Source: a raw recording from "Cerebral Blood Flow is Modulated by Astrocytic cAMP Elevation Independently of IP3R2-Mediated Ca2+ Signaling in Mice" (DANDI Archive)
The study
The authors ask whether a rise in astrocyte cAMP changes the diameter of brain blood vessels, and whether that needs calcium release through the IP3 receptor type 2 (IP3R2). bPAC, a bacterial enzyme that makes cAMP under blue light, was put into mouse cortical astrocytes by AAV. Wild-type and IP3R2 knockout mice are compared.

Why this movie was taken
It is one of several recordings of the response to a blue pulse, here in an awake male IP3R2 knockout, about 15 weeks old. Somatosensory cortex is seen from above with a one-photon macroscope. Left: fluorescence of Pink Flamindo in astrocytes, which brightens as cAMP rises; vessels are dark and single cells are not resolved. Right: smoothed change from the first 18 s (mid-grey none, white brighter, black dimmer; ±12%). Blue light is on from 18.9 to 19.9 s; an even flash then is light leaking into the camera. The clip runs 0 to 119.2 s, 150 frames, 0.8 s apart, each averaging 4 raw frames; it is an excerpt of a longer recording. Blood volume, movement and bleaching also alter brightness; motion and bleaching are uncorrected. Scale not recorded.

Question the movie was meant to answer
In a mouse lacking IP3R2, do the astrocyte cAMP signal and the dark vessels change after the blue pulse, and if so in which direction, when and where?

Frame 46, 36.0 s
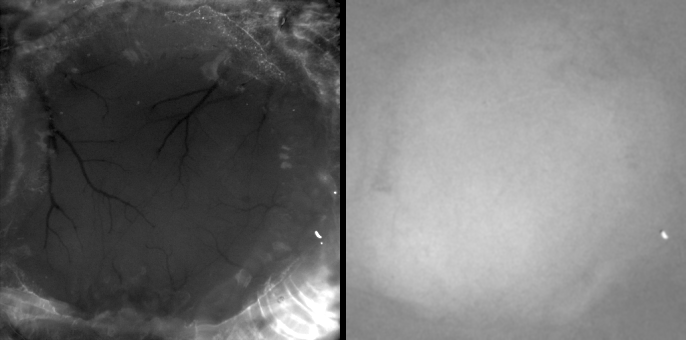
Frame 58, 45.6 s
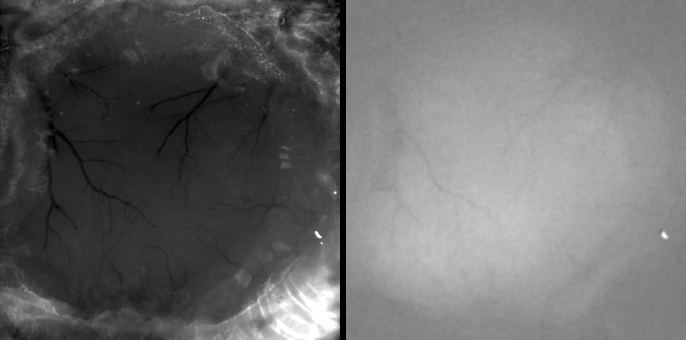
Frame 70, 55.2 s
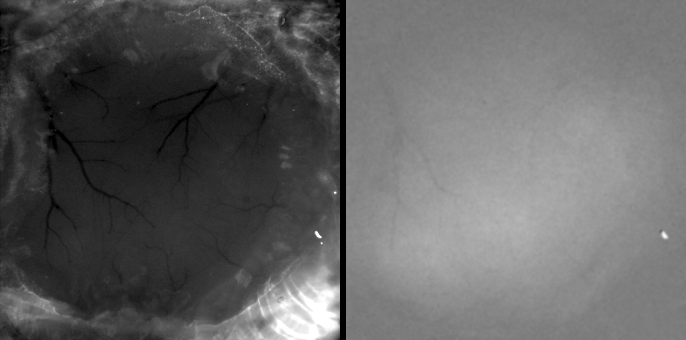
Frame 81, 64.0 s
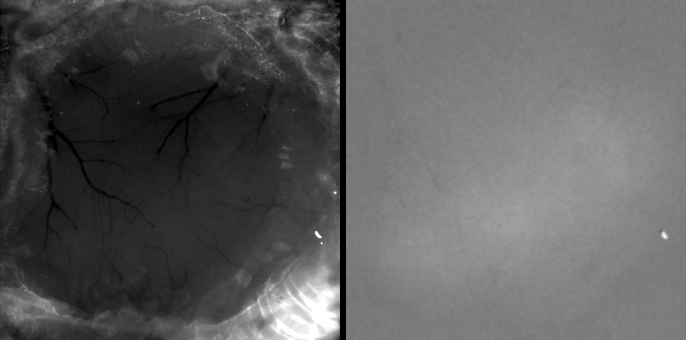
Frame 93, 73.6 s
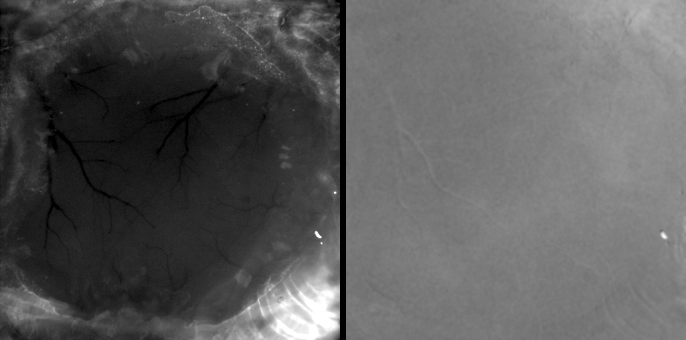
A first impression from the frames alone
Vessel darkening follows each probable movement episode, so the late blood increase may be tied to movement rather than to the blue pulse. Relief-like edges outside the window mark probable movement at 33.6 s, about 72 to 78 s and about 108 to 112 s. Darker vessel streaks follow each: from 37.6 s to about 52 s, at 80.8 s and 88.0 to 88.8 s, and from 114.4 s. The notes treat the 37.6 to 52.0 s darkening as possibly late and cAMP-linked, but its onset about 4 s after the 33.6 s event gives a competing cause. Movement and arousal change cortical blood volume in awake mice. The first darkening is the longest and strongest, so cAMP might add to it. Earlier darkening at 22.4 to 24.0 s lacks a clear preceding movement, and three events is few.

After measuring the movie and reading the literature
Vessel contrast fades during movement; pulse darkening comes earlier
When these mice move, dark surface vessels stand out slightly less from the tissue around them for about three seconds (21 of 24 events), whereas in this mouse the long increase in vessel contrast starts right after the blue light, about 13 seconds before its first detected movement.

The first reader noticed vessels darkening after movement in an awake knockout mouse and suggested that the late blood increase belongs to movement, not to the blue pulse. The deciding controls (no light, no bPAC, a hemoglobin reference, behaviour video) are not available, so cause is untested throughout. The contrast used here is relative: after the pulse vessels brighten too, by 5.3% against 6.1% in tissue.

The movement times are right: displacement occurs at 33.6-34.4, 72.0-76.8 and 106.4-109.6 s, and short dips in contrast follow at 39-40, 80.8 and 114.4 s. The causal reading fails on timing. Contrast averaged -0.74 points over the 16 frames from 20.8 s until the first movement, at both strict and loose thresholds, against a baseline SD of 0.07. The later event adds a 0.3-0.5 point dip to that plateau. Contrast was also negative before the first strict-threshold movement in all six movies, weakly in rec_16130293. The wild-type rec_16130298 shows strong contrast without strict-threshold movement, but a marginal 0.02 px shift at 22.4 s precedes it, so I do not rely on it.

At movement itself, contrast changes the other way: vessels stand out less, in 21 of 24 events (mean +0.32) and 21 of 21 when onsets near the pulse are left out (0 of 1000 shuffles as large). The trees appear in event maps of all movies, and in main and rec_16130254 by eye. It fades by about 4 s. Image shift and plain blur do not account for it. Unsmoothed left-panel depth agrees in four movies (n=11).

Against calling this vessel lightening, absolute vessel brightness rose in only 12 of 24 events; in the main mouse tissue dimmed more than the vessels. Widths did not narrow. Changed absorption by vessels, by tissue blood, or residual optical effects all remain possible.

Darkening after movement was near chance: 13 of 23 events below the pre-event level, p=0.055 to 0.70 by threshold. A small undershoot is not excluded: residuals during the pulse response (n=7) and left-panel depth hint at one.

The six movies cover about four windows, so events are not independent. Published work already describes movement-linked haemodynamic effects on fluorescence and on vessel diameter. The source paper could not be opened; its title claims cAMP-linked flow modulation independent of IP3R2. The practical lesson: brief movement can interrupt the pulse-linked contrast here, but there is no good sign that it creates it.

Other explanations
A. Movement causes the 37.6-52 s darkening (reader's proposal): for, a 0.3-0.5 dip after 33.6 s and p=0.055 at the loosest threshold. Against: plateau already present before movement in main; 13 of 23 events below pre-level afterwards, near chance. About 7% for the whole darkening, 25% for a part of the 38-40 s dip. 
B. Pulse contrast is only sensor brightening, greater in tissue than vessels: for, same time course, vessels brighten in absolute terms. Against: ratio rises late in 6 of 6. About 50%. 
C. Pulse contrast includes added blood or dilation: for, that ratio. Against: widths show no consistent increase (unreliable in main). About 45%. 
D. Movement contrast loss is defocus, z-motion or dilution by light redistribution: for, simultaneous displacement, depth falls without narrowing, absolute vessel change inconsistent. Against: outside structures change less than predicted (their depth may differ). About 20%. 
E. Vessel constriction: for, early onset, published contraction in another area. Against: FWHM +1.6±0.9% at onset, not narrower (n=11). About 20%. 
F. Venous oxygenation: for, dark trees, no narrowing. Against: very early; vessel type unknown. About 25%. 
G. Tissue blood volume rises and dims the flanks: for, tissue dims in 8 of 10 events of the main mouse. Against: tissue does not dim in the other windows on average. About 30%.

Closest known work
Nearest: PMC12119086 (opened passages): two-photon GFP in behaving mice. Same: activity-independent fluorescence changes (about 1%) at locomotion onset, attributed to haemodynamic occlusion; vessels can contract at onset (ACC example). Differs: two-photon, visual and cingulate cortex, measured running. What remains new here is only the one-photon Pink Flamindo case with brief displacement events. 
PMC4181491 (opened in full): abstract; in somatosensory cortex pial vessels dilate and most dural vessels constrict in locomotion. Diameter measured; here contrast. 
PMC7556878 (opened passages): locomotion drives arterial dilation, measured 3-4 s after onset; supports the reader's premise. 
PMC4922613 (opened passages): global haemodynamics correlate with pupil. 
PMC6981284 (opened passages): Pink Flamindo in astrocytes under noradrenaline; no vessel data in the passages read. 
PMC5290324 (search abstract only): light alone dilates vessels in naive mice.

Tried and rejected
Left-panel FWHM and depth in main and rec_16130254: rejected, median vessel level 14-19 of 255 with clipping and drift. In the four better-exposed movies left-panel depth fell by 3.0-3.6% at onset (n=11), so the effect is not made by right-panel smoothing alone; it also showed +1.5 to +1.8% rebound 4.8-5.6 s later and +2.7% at 7.2 s, which favours a small undershoot in those movies. In the 27-62 s window, residual contrast was -0.11 to -0.16 at 4.8-9.6 s (n=7), also favouring a small undershoot; those residuals include the ratio's drift. Frame averaging (0.8 s, 4 raw frames) limits onset timing: change at -0.8 s was +0.20 (p=0.006), +0.28 (p=0.001), but +0.08 (p=0.09) at the loosest threshold. The excerpt holds few movements. Thresholds were chosen by eye, then varied. Events are not independent (about four windows). Searches ran out; a check failed on an import.

